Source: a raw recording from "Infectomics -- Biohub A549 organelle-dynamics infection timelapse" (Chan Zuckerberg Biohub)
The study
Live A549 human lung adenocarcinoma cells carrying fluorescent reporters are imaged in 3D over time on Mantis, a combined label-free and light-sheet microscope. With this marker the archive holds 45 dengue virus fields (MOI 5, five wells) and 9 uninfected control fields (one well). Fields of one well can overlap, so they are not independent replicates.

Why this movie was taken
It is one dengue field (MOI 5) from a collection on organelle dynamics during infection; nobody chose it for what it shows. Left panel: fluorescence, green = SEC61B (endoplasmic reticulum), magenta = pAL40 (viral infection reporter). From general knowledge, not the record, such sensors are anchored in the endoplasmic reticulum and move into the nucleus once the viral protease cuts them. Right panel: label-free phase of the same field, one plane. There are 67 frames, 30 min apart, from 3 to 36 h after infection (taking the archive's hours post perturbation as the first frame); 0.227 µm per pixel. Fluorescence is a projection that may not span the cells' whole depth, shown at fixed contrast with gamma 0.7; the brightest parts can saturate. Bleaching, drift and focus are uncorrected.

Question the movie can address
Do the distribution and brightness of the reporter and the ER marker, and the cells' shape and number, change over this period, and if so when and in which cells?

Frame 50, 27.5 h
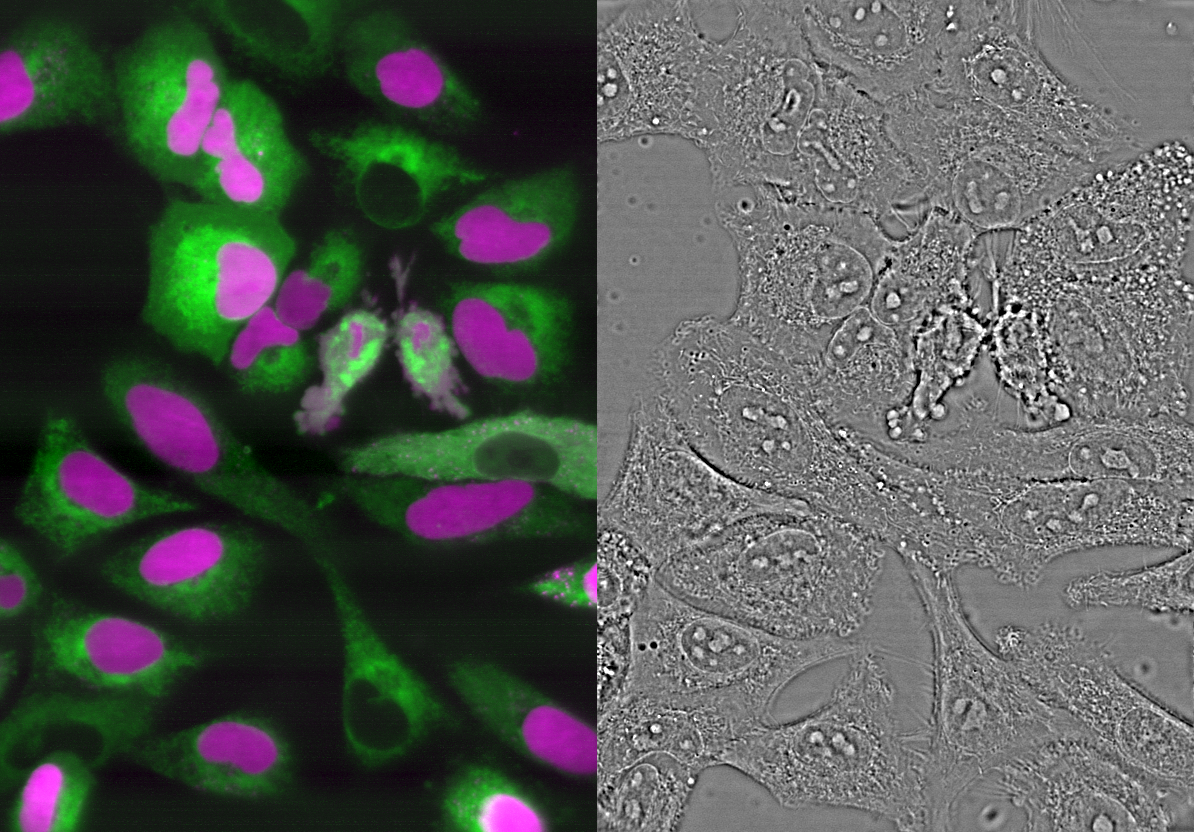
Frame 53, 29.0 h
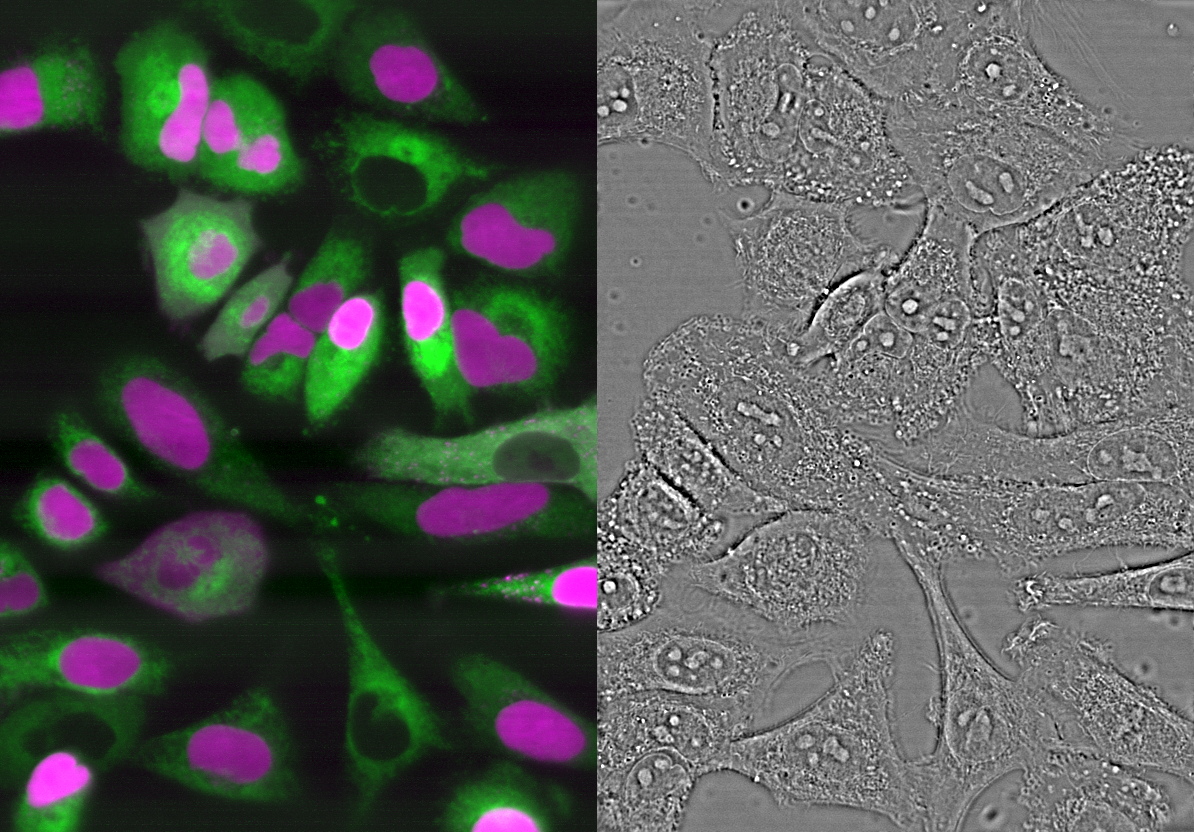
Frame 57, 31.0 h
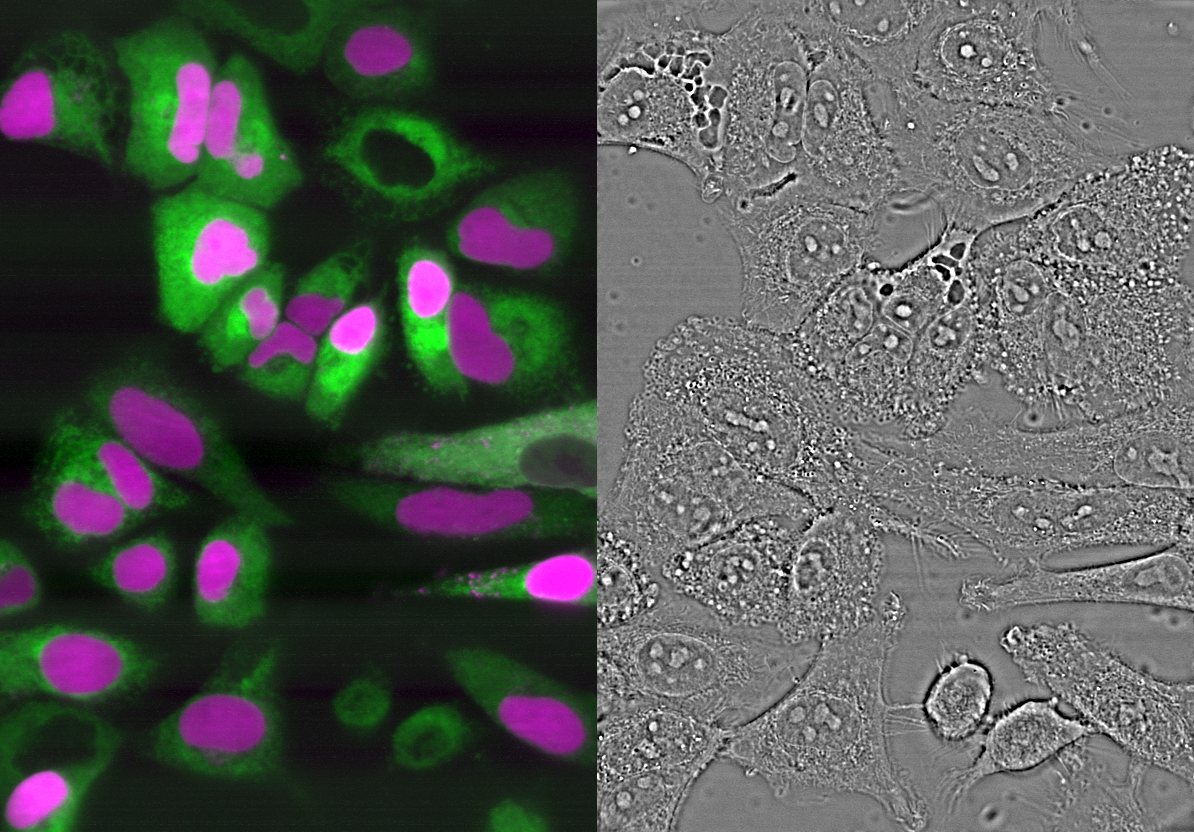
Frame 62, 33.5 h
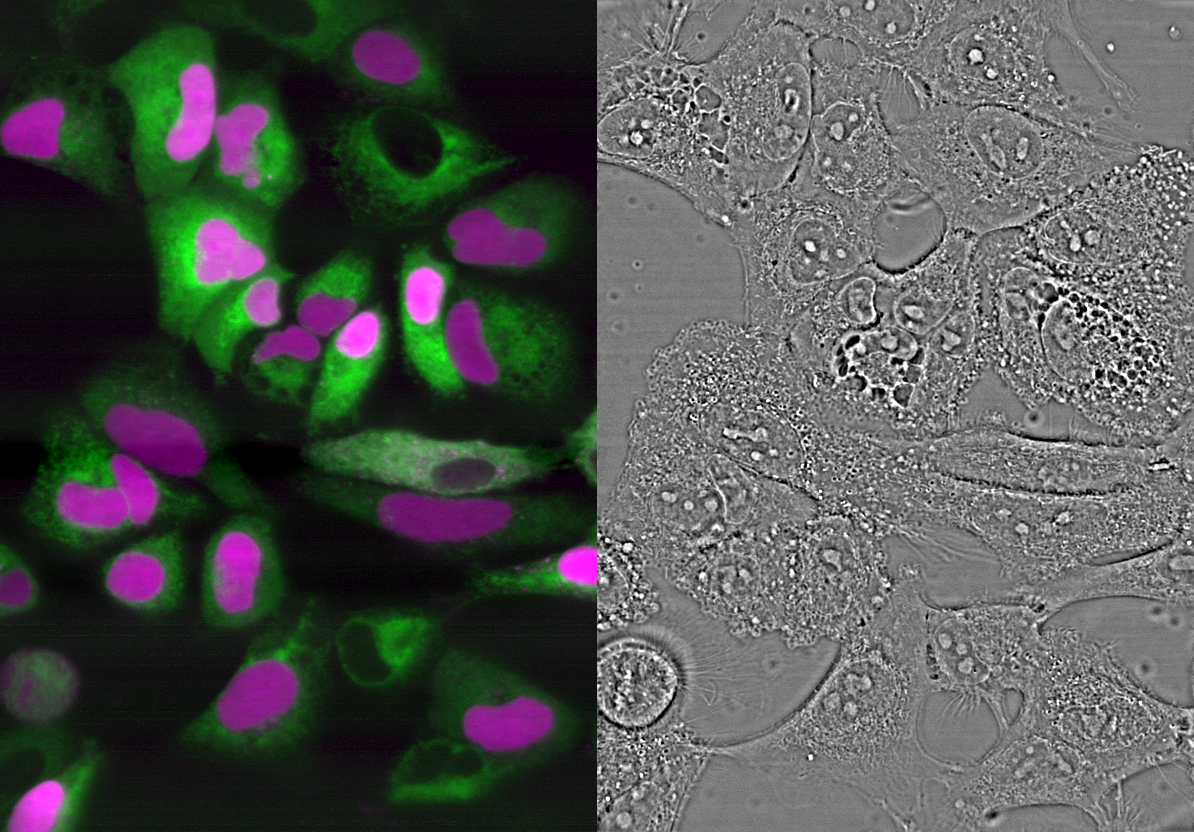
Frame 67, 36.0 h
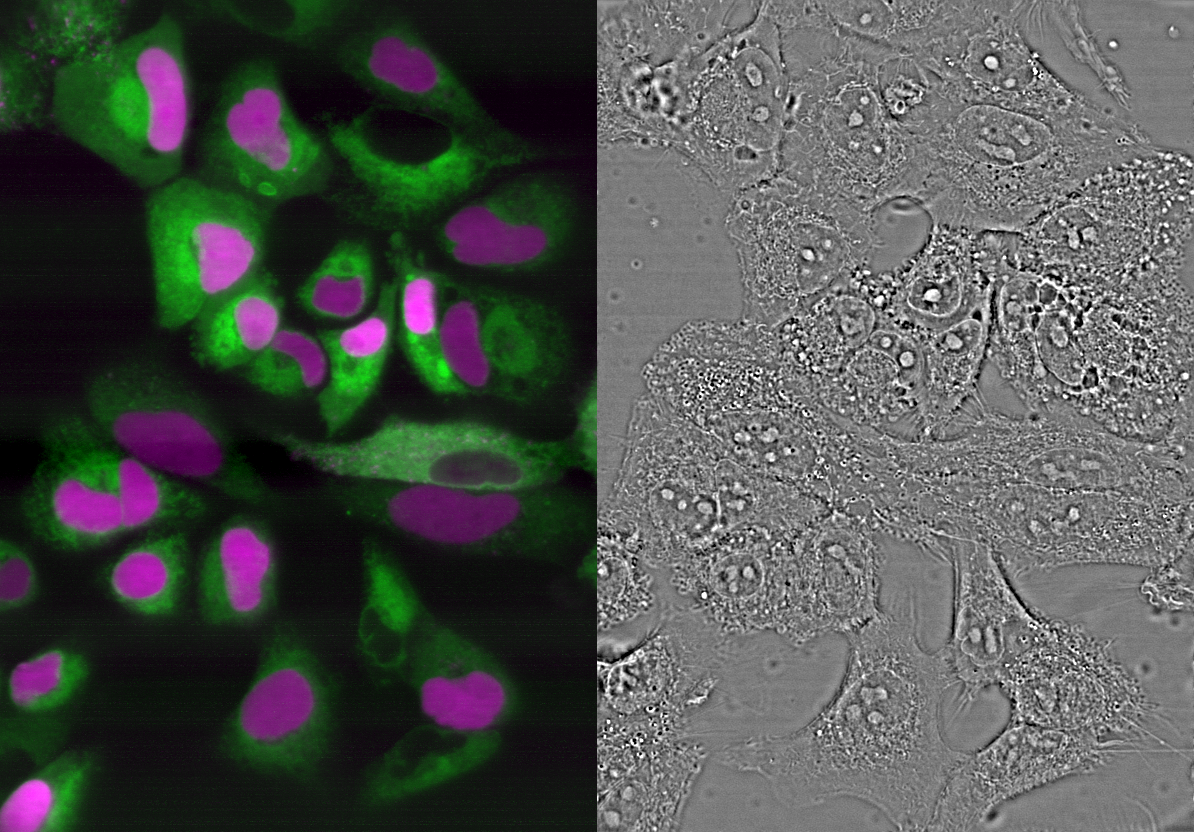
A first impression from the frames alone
Small SEC61B-outlined bodies appear beside a fragment-like, lobed nucleus. Seen: this daughter's nucleus is constricted into lobes from about 24 h. From about 30 h its small lower lobe looks mixed with SEC61B signal, a bright SEC61B crescent lies below it by 33 h, and by 35-36 h one or two compact oval, ring-like SEC61B bodies are distinct in the cytoplasm with little pAL40. The notes do not mention them. Inference: they could be ER whorls or convoluted membranes, ER around an inclusion or autophagosome, or the membrane of a micronucleus that lost compartmentalisation and leaked pAL40. Engulfed debris or one vacuole rim could look alike.

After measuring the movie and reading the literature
Oval ER rings late in one dengue-reporter-positive cell
In one of roughly 25 cells in a dengue-exposed field, one or two small oval rings of endoplasmic reticulum, up to about 4 µm long, appeared in the cytoplasm in the last three hours of filming; they did not visibly bud from the cell's misshapen nucleus and look like ER rings already described in stressed cells.

What cannot be tested comes first: without z-planes, electron microscopy, or stress and viral stains, neither closure of the rings, nor their identity, nor a link with dengue can be established. What is seen is one cell of roughly 25 in this field.

That cell is the right-hand daughter of a division at about 22.5-23 h. Its pAL40 reporter is nuclear, which by general knowledge means the viral protease has cut it. It has no ring in frames 55-60, a SEC61B crescent at 61 and rings from 62-63, 33.5-34 h. In frames 65-67 there are one or two ovals, the larger 3.2-3.9 by 1.9-2.4 µm, about 1.7-2 times brighter in SEC61B than nearby cytoplasm and without detectable pAL40. Their centres are only 6-19% below the rim, and one mask measure showed no dip. They change number and position each half hour. In phase the large oval stands out from random positions in frames 65 and 66 but not 67, and the small ones never do; an earlier score was negative. Sharpness rises slightly at frame 62, so focus may set part of the apparent onset, and projection could make a curled sheet look closed.

The nuclear origin is not supported. The projection seems to show a lower nuclear piece fading in frames 51-58, but phase shows that lobe and its nucleolus still present, and the lobes are together again by 59-62. I infer that the lobe partly left the projected depth or was overlain by ER. No budding is visible in half-hour frames. A ruptured micronucleus would also lack reporter, so DNA staining would be needed to exclude it.

The nearest paper I opened is PMC8026990: under ER stress, Sec61β forms oval rings up to 5 µm, several per cell, from condensed signal. Dengue activates PERK signalling (PMC4823927), so such bodies would be unsurprising, but stress was not measured here. A single ER sheet closed around cytoplasm fits nearly as well, and the arc joined to a ring in frame 64 favours it. Flavivirus replication compartments are reported as perinuclear clusters (PMC10754076).

One of three further dengue fields (A4) has a weaker similar body; two control fields of one well have none recognised. My detectors were unspecific and missed the index rings as a track. This does not show dependence on infection. I judge it a real ER rearrangement of a known kind, a whorl at about 45%. Half-hourly z-stacks, correlative EM and counts over all fields would decide.

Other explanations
1. A single ER sheet curled or closed around cytoplasm, autophagosome cargo or another organelle (about 30%). For: arc joined to a ring in frame 64, fast reshaping. Against: strong enrichment for one cisterna. Not separable from a whorl here.
2. ER around an engulfed piece, macropinosome or an indentation by the brighter neighbouring cell (about 15%). For: near the cell edge and a brighter neighbour; thin phase outline in 65-66. Against: vacuoles elsewhere in the movie are dark in green with strong phase contrast.
3. Folded ER, ruffle or overlap made ring-like by the projection or by the focus change at frame 62 (about 5%). Against: ovals in five frames, phase outline in two.
4. Membrane of a micronucleus or detached nuclear lobe that leaked reporter (about 3%). Against: nuclear outline and nucleoli continuous in phase, lobe retained, rings apart from it, no budding in half-hour frames. A leaked micronucleus would also lack reporter, so only DNA staining excludes it.
5. Viral replication compartment or convoluted membranes (about 2%). Against: described as perinuclear clusters; no viral marker here.
6. OSER driven by the tagged SEC61B (a cause, overlapping the whorl reading; untested). Against: PMC8026990 reports no increase in whorls with Sec61β overexpression, and the brightest cells of this field at frames 1-32 show no smooth oval of this kind in a sampled view. The tag used here is not stated.

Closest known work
Nearest: PMC8026990 (opened in passages): ER whorls after ER stress, oval rings up to 5 µm, Sec61β-positive, filmed live. Same: marker, shape, size, emergence from condensed signal. Differs: thapsigargin and other stressors, mainly NRK cells, EM proof of layers; no dengue in the passages read. It cites older concentric whorls in herpes simplex infected cells. Left as new: only that similar-looking rings were seen in one dengue-reporter-positive A549 cell.
PMC10754076 (opened in passages): live ER clusters converging into perinuclear compartments in Zika-infected HeLa. Same: live flavivirus ER remodelling. Differs: dense clusters, not smooth ovals.
PMC9640912 (opened in passages): dengue protease reporter with ER marker in U2OS, ER signal expansion; no rings in the passages read.
PMC4823927 (opened in passages): dengue activates PERK pathway markers at 12-24 h; no rings in the passages read.
PMC8605325 (opened in passages): micronucleus rupture, background for the nuclear rival.
PMC7708840, PMC2737311, PMC8430881 (abstracts only): Zika tubular matrices and OSER structures.

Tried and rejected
Ring template matching found the index rings at frame 66 (0.76, 0.73) but scored nuclear rims, debris and plain ER patches equally high in controls and dengue. A compact-body detector with persistence gave 2, 9, 5 and 5 tracks in dengue fields (main, A4, A3, B4) and 2 and 1 in controls; on inspection most were diffuse perinuclear ER, and it caught the index rings only in frames 64 and 66 and not as a track, so no frequency claim is made. First phase score negative; second positive for the large oval in frames 65-66 only. Thresholded area of the lobed nucleus was uninterpretable because it merges with its sister in most frames. Raw z-planes were not available.

